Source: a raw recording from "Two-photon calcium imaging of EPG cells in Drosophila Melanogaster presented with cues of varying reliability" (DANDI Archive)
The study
The authors ask how the reliability of cues shapes the head-direction signal of Drosophila EPG (compass) neurons, and how cues are combined and learned. Head-fixed flies walk on an air-supported ball with a visual stripe and/or wind as cues.

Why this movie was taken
It is one recording of many, not chosen for its content. Adult female, fly 63, 60D05/GCaMP7f; GCaMP7f brightens with calcium, a proxy for activity. A bright stripe rotates in open loop, independent of the fly's turns; its speed, direction and position are not in the file. The protocerebral bridge runs across the frame; each half maps the full circle of directions. Top: two-photon fluorescence, mean of 12 planes, so depth is lost. Bottom: rise above each pixel's 20th percentile in this clip; leftover brain movement also shows there. 138 frames, 0 to 29.88 s, about 0.22 s apart, two volumes averaged per frame. Rigid in-plane motion correction, smoothing, fixed contrast; no bleaching correction stated. Scale not recorded; the view is rotated and may be mirrored. Recorded ball heading (given to 27 s) is constant from 1 to 7 s, then changes.

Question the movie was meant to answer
How is EPG activity distributed along the bridge over time while the stripe rotates independently of the fly, and does it change with the fly's own turning?

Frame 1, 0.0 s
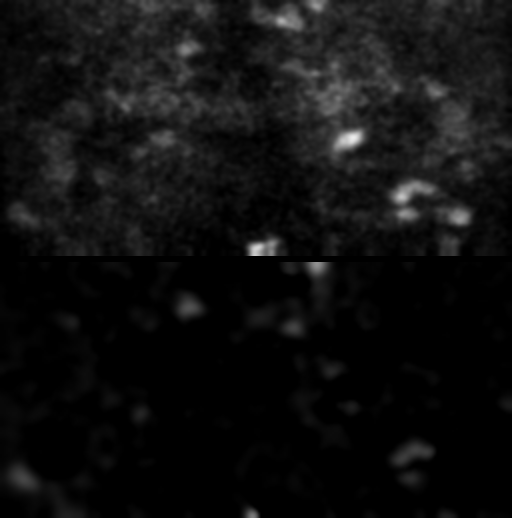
The EPG neurons are the fly's compass cells. Each has dendrites in a wedge of the ellipsoid body and sends an axon to one glomerulus of the protocerebral bridge. Known work shows that local excitation and broad inhibition in this ring network sustain one bump of activity, which turning signals shift and visual inputs anchor to landmarks. Because each half of the bridge carries the whole circle, one heading should appear as two peaks, one per half, moving the same way along it, like windshield wipers (PMC5440168). Here the stripe rotates regardless of the fly's steering, so visual and self-motion cues can disagree, and the bump may follow either, or neither.

At the start, EPG axons form a dim, patchy arch with no compass bump: no glomerulus in either half stands clearly above its baseline. The spots that do rise lie off the arch, including one just outside the outer end of one half, so they should not be read as heading. They are probably cell bodies or neurites, and their rise may reflect brain movement at the start of the recording more than calcium.

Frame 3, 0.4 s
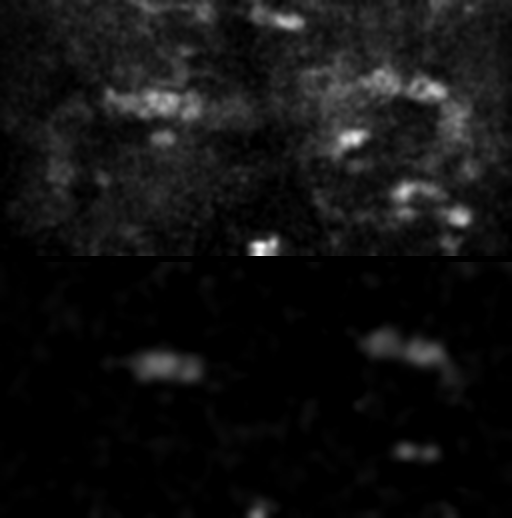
The EPG network now shows a clear compass bump: calcium rises together in two groups of neighbouring glomeruli, one in each half of the bridge, while the rest of the arch stays dim. One peak sits mid-half and the other farther from the midline, about the offset expected of two copies of one heading. Both are faint at 0.2 s and strengthen in place by 0.4 s, so this is growing amplitude, not a bump travelling along the bridge. Shared drive from the stripe, or a change in the fly's walking or arousal, could strengthen recurrent excitation here; the movie cannot separate these.

Several off-arch spots from the first frame vanish by 0.2 s, too abruptly and widely for GCaMP7f decay alone, so brain movement is likelier. Movement settling may also exaggerate the early rise, but the later increase is confined to the paired glomeruli, favouring real activity.

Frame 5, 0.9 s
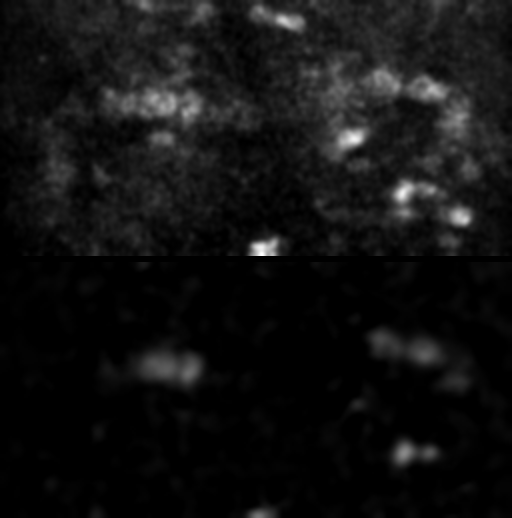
The EPG network is holding its bump in the same paired glomeruli, with a hint that activity is starting to lean one way along the bridge. In the half where the bump sits mid-half, the glomerulus nearer the midline gains on its neighbour until the two are about equal. In the other half, the main peak dims slightly while a faint signal becomes distinct one step farther out. Both changes point the same way along the bridge, as a rotating heading estimate should, but each is close to frame-to-frame flicker, so a shift is only tentative. Recurrent excitation could hold the bump here while visual or turning input begins to pull it; the stripe's position is unknown, so neither source can be identified.

The paired spots below the arch brighten steadily. They may be somata or neurites of active neurons, with calcium following a different time course from the axons, though slight depth movement could also raise them.

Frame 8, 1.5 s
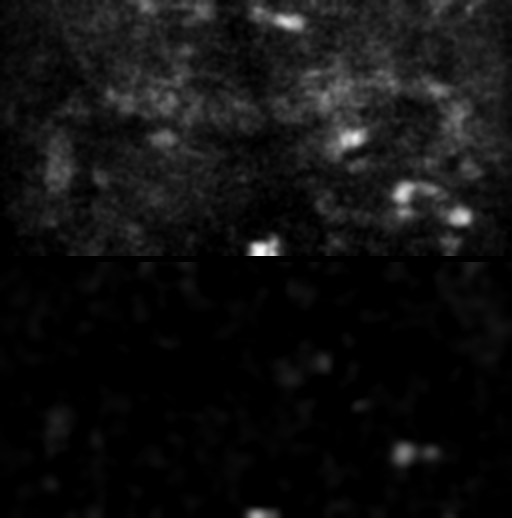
The EPG network's compass bump leaves its first position and probably begins to reappear at a different one. Calcium falls together in both halves of the bridge, and by 1.3 s neither peak stands above baseline, as if the paired neurons cease firing and GCaMP7f then decays. At 1.5 s, faint calcium appears at the outer end of one half and the inner part of the other, about twice the off-arch noise in both. That is a plausible paired position, roughly opposite the first on the ring, so the bump has either crossed quickly or faded and re-formed; no travel between the two is resolved. As the first pair fades, the outermost active glomerulus in one half stays relatively bright, so the lean seen at 0.9 s persists until the pair is lost.

The bright spots off the arch hold steady, which argues against the brain leaving focus and suggests they do not track the bump. Recorded ball heading is constant from 1 s, so a turn is unlikely to explain the change. The rotating stripe could pull the bump off its old place, while weak walking-related drive could keep it small.

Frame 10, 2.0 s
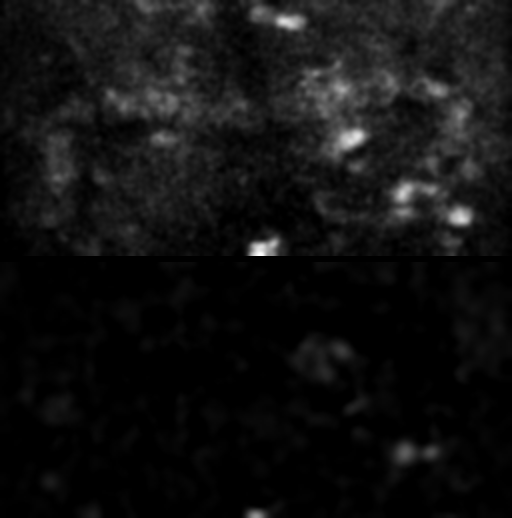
The EPG network is probably rebuilding a weak bump at the new place, since the paired activity glimpsed at 1.5 s lasts through all three frames. In the half where the bump sits near the midline, calcium rises and spreads across neighbouring glomeruli. By 2.0 s the patch nearest the midline has faded and activity lies farther out. In the other half, the outer-end signal persists at 1.7 s, then dims and seems to edge up the arch toward the midline. Both shifts run the same way along the bridge, as a rotating heading estimate should, but the second is close to noise.

Recorded ball heading is constant here, so if the drift is real, the rotating stripe or spontaneous drift of a weakly anchored bump is likelier than a turn. Bright off-arch structures keep their positions, making brain movement a poorer explanation. The paired spots below the arch dim slightly as the axon signal grows, so they still do not follow the bump.

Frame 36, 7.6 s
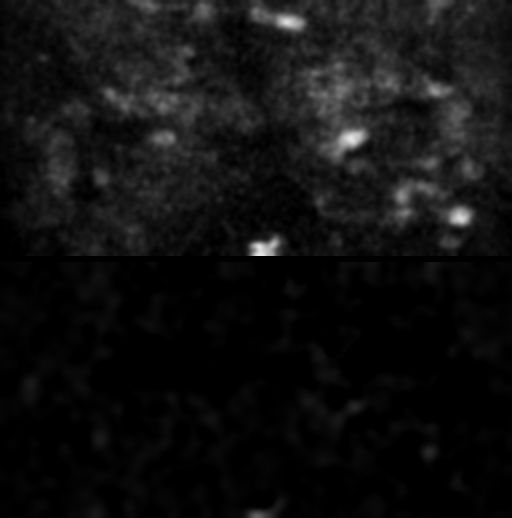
The EPG network carries only a weak compass signal, but it keeps alternating between the same two paired positions. Calcium rises in the mid-half and mid-to-outer pair at about 2.2–2.8, 4.1–4.6 and 6.1–6.7 s. Between these, faint activity appears at the outer end of one half and the inner part of the other, near 3.5, 5.7 and 7.2 s, a cycle of about 1.9 s. The bump weakens as it cycles: the mid-half peak at 4.1 and 6.1 s is half or less of that at 2.4 s, and the outer–inner phases are barely above noise. By 7.6 s little stands above baseline.

Recorded ball heading is constant until 7 s, so turning cannot be moving the bump. The rotating stripe, bringing the same directions back each cycle, is the likeliest pacemaker, with weak recurrent excitation or low arousal keeping the bump small. The paired spots below the arch are dimmer than at 2.0 s and do not rise with the 6.1 s pair, so they still do not track the bump.

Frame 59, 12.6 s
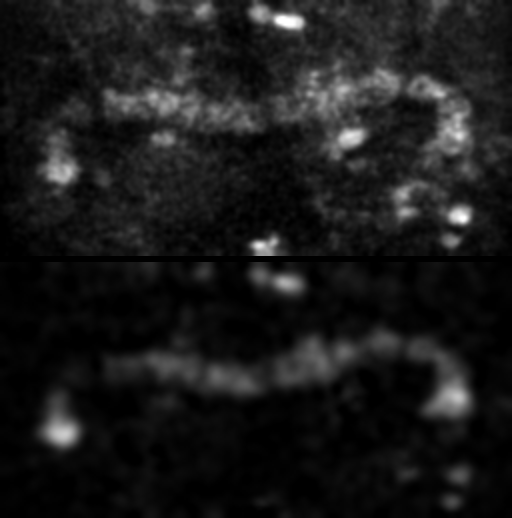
The EPG network switches from a weak signal to a strong compass bump. Calcium rises first in the mid-half and mid-to-outer pair at 7.9 s, and by 8.5 s it is more than twice as high as at any earlier time. The bump then moves to the outer–inner pair by 9.2–9.6 s, returns to the first pair at 10.0–10.5 s, and repeats: outer–inner at 11.1–11.3 s, mid-half at 11.8–12.2 s. One cycle takes about 1.9 s, roughly 190° per second if the bump goes right round, with uneven steps. At 12.4 s both peaks lean the same way along the bridge, one toward the midline and the other toward its outer end. At 12.6 s activity is dim and broad with the opposite outer end rising, favouring the circle wrapping round, probably blurred by frame averaging.

Recorded heading first changes between 7 and 8 s, so walking or arousal probably raises the bump's amplitude; in other flies amplitude grows with rotational speed (PMC9729112). The recorded turning is too small and too often reversed to carry the bump round at this rate, so the stripe more likely sets the rhythm.

The brightest spot above the arch also strengthens, and brightens around the outer–inner phases.

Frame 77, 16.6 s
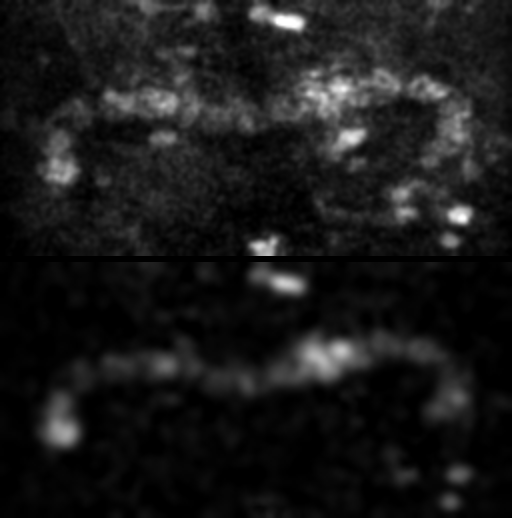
The EPG network still circulates a strong compass bump, in the same direction and with about the same period as before. The outer–inner pair strengthens from 14.8 s, starts to advance along both halves at 15.3 s, and returns at 16.6 s, about 1.8 s after it first emerged.

The bump moves unevenly: it lingers at the outer–inner pair, reaches a roughly opposite pair by 15.7 s, and lingers there until 16.1 s. Peaks are sharp during these pauses and broad between them, probably because fast bump motion is blurred by averaging and slow GCaMP7f decay. At 16.4 s one half's activity spreads toward the midline as its outer end rises, favouring a forward wrap, though a backward swing or a fade and rebuild remains possible.

Recorded heading changes by no more than about 25° from one second to the next here, far too little to step the bump half-way round the circle twice per cycle. The stripe is the likelier driver, perhaps through an uneven visual map, but its position is unknown.

The brightest spot above the arch rises and dims roughly once in this cycle, brightest with the outer–inner pair; it may be an EPG soma.

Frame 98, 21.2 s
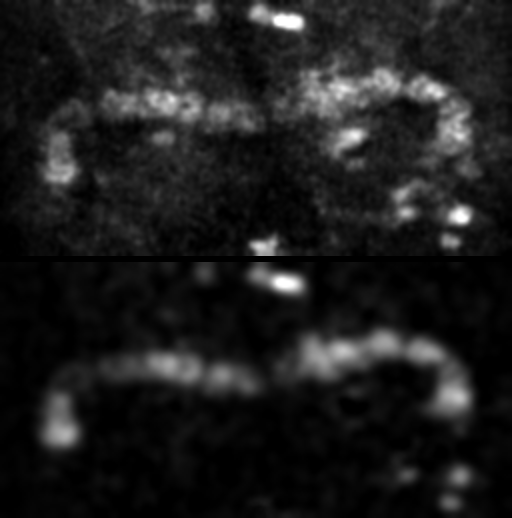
The EPG network still carries a strong compass bump, but it dwells at two roughly opposite places and crosses quickly between them. From 19.4 to 20.1 s, calcium holds mid-half on one side and mid-to-outer on the other, with little drift. By 20.5 s it occupies the outer–inner pair, where it strengthens until 20.9 s and edges forward in both halves: away from the midline in the inner part, and toward it from the outer end. The broad pattern at 21.2 s resembles the two places overlaid, so a crossing probably fell within one averaged frame, helped by slow GCaMP7f decay. The pattern at 19.2 s recurs after 2.0 s, little different from before.

Recorded heading drifts by about 30° at most between one-second samples, so turns cannot explain half-circle steps of this regularity. A stripe whose positions map unevenly onto the ring, or a bump switching between competing cues, remain possible. The bright spot above the arch is strongest with the outer–inner pair, supporting an EPG soma tuned to that heading.

The forward drift within the outer–inner dwell favours one-way rotation, but the crossings are too fast to exclude back-and-forth switching.

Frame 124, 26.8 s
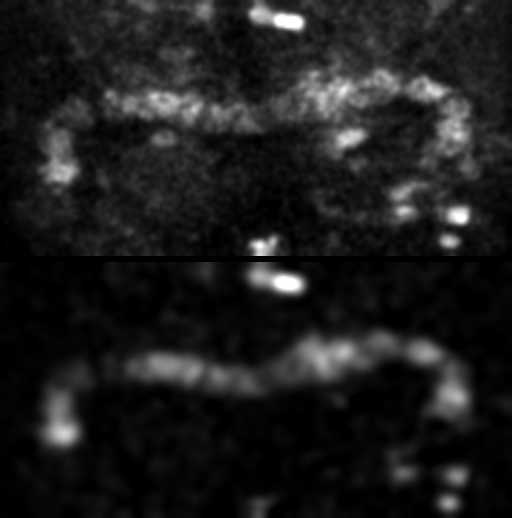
The EPG network remains in the same strong regime, with its bump still alternating between two roughly opposite places about every 1.9 s. Calcium holds mid-half on one side and mid-to-outer on the other from 25.3 to 25.7 s, then at the outer–inner pair from 26.2 to 26.6 s. The broad pattern at 26.8 s closely matches 21.2 s, again probably both places blended within one frame.

Direction is mixed. Between 24.9 and 25.3 s, activity in one half seems to move outward from near the midline, while in the other the outer end brightens before the glomerulus farther in, opposite to earlier cycles. Yet at 26.2–26.6 s both peaks of the outer–inner pair advance forward, as before. One odd crossing therefore does not overturn one-way rotation.

That odd cycle is also displaced: at 25.3–25.7 s the bump sits about one glomerulus nearer the midline in one half and nearer the outer end in the other. Recorded heading jumps by about 65° between 23 and 24 s, so this turn may have shifted the bump, though a single case cannot show it. The regular alternation is too fast for the recorded turning and is more likely stripe-paced.

The brightest spot above the arch again peaks with the outer–inner pair and dims with the other, strengthening the case for a tuned EPG soma.

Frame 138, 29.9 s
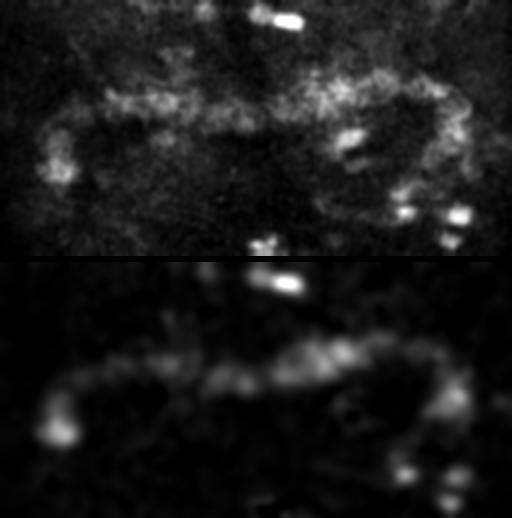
The EPG network ends the movie still alternating between its two roughly opposite places, about every 1.9 s. Calcium holds at the outer–inner pair from 28.1 to 28.6 s, then is centred at the opposite pair by 29.2–29.4 s. The first crossing is brief, with one blended frame at 28.8 s. By 29.9 s both pairs are weak, with the outer–inner pair regaining weight, so the return is caught midway.

The direction leans forward. During the outer–inner hold, both peaks edge the way they did in earlier cycles. As the bump leaves the opposite pair at 29.7 s, activity lasts longest nearest the midline in one half and at the outer end of the other, also the forward side. The crossings themselves are still too fast to follow, so one-way rotation is favoured, not proven.

Such regular timing suggests a periodic drive. The same rhythm ran, weakly, while recorded heading was constant, so the stripe is the likelier pacemaker, with walking or arousal setting the bump's strength. No heading is given after 27 s, so this last cycle cannot test that.

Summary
EPG neurons hold heading as one bump of activity in a recurrent ring, which appears as paired peaks in the two halves of the bridge. GCaMP7f shows such a pair mid-half and mid-to-outer by 0.4 s, then a faint outer–inner pair from 1.5 s. These two places keep alternating: the first returns near 2.4, 4.4 and 6.4 s, the second near 3.5, 5.7 and 7.2 s. This weak bump is already cycling about every 1.9 s, and fades over the first 4 s.

From 7.9 s the bump grows, and by 8.5 s it is more than twice as strong as at any earlier time. It stays strong to the end with the same 1.9 s period, dwelling at the two roughly opposite pairs with rapid crossings blurred by frame averaging and calcium decay. Within the outer–inner dwell, activity advances the same way in both halves in cycle after cycle. That favours one-way rotation, at about 190° per second, although the fast crossings cannot exclude back-and-forth switching and one, near 25 s, looks reversed. The likeliest account is stripe-paced timing, with walking or arousal setting amplitude.

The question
The movie answers this partly. EPG activity forms paired peaks that alternate between the mid-half/mid-to-outer pair (0.4, 19.4–20.1, 25.3–25.7 s) and the outer–inner pair (17.0, 20.9, 28.1–28.6 s); 21.2 and 29.9 s catch blended patterns.

Between 1 and 7 s, with ball heading constant, the bump is weak but shows the same rhythm. Heading first changes between 7 and 8 s, and amplitude rises sharply while the period stays at 1.9 s. Later recorded turning is slow and often reversed, with no comparable swing at that period, so it cannot be driving the cycle. Two other recordings of this fly and one of another fly show the same period despite different turning, and a third fly shows about twice that period, as expected if the stripe sets the pace. In two of these recordings (one per fly), as here, the bump strengthens about when recorded heading begins to change. The fly's behaviour therefore seems to change bump strength more than timing. Constant heading does not prove standing still, and without stripe position, tracking of the stripe is inferred, not shown. A displaced cycle after a 65° heading step near 23–24 s hints at an added turning contribution, but it is a single case.

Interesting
1. The EPG bump gains amplitude around 8 s without a change of rhythm, which could mean that locomotion or arousal scales the ring's gain while vision sets its timing. In other work, bump amplitude grows with rotational speed (PMC9729112). I am sure of the pattern, less so of the cause. Aligning amplitude and phase to ball speed and stripe position across repeated walking and resting bouts would test it.

2. The bump dwells at two roughly opposite places instead of moving evenly, while in another fly with the same period it advances more smoothly along one half of the bridge. Uneven visual-to-EPG mapping in this fly, a gap in the stripe's visibility or competing cues could cause this. I am fairly sure of the dwelling, moderately sure of one-way direction. Faster unaveraged imaging, with the stripe reversed and run at several speeds, would separate these.

3. The brightest spot above the arch peaks with the outer–inner pair, perhaps slightly after it, so it may be the soma of an EPG neuron tuned to that heading. My confidence is moderate, since movement or overlying neurites could contribute. Single-cell labelling and tracing, plus its correlation with each glomerulus, would test it.

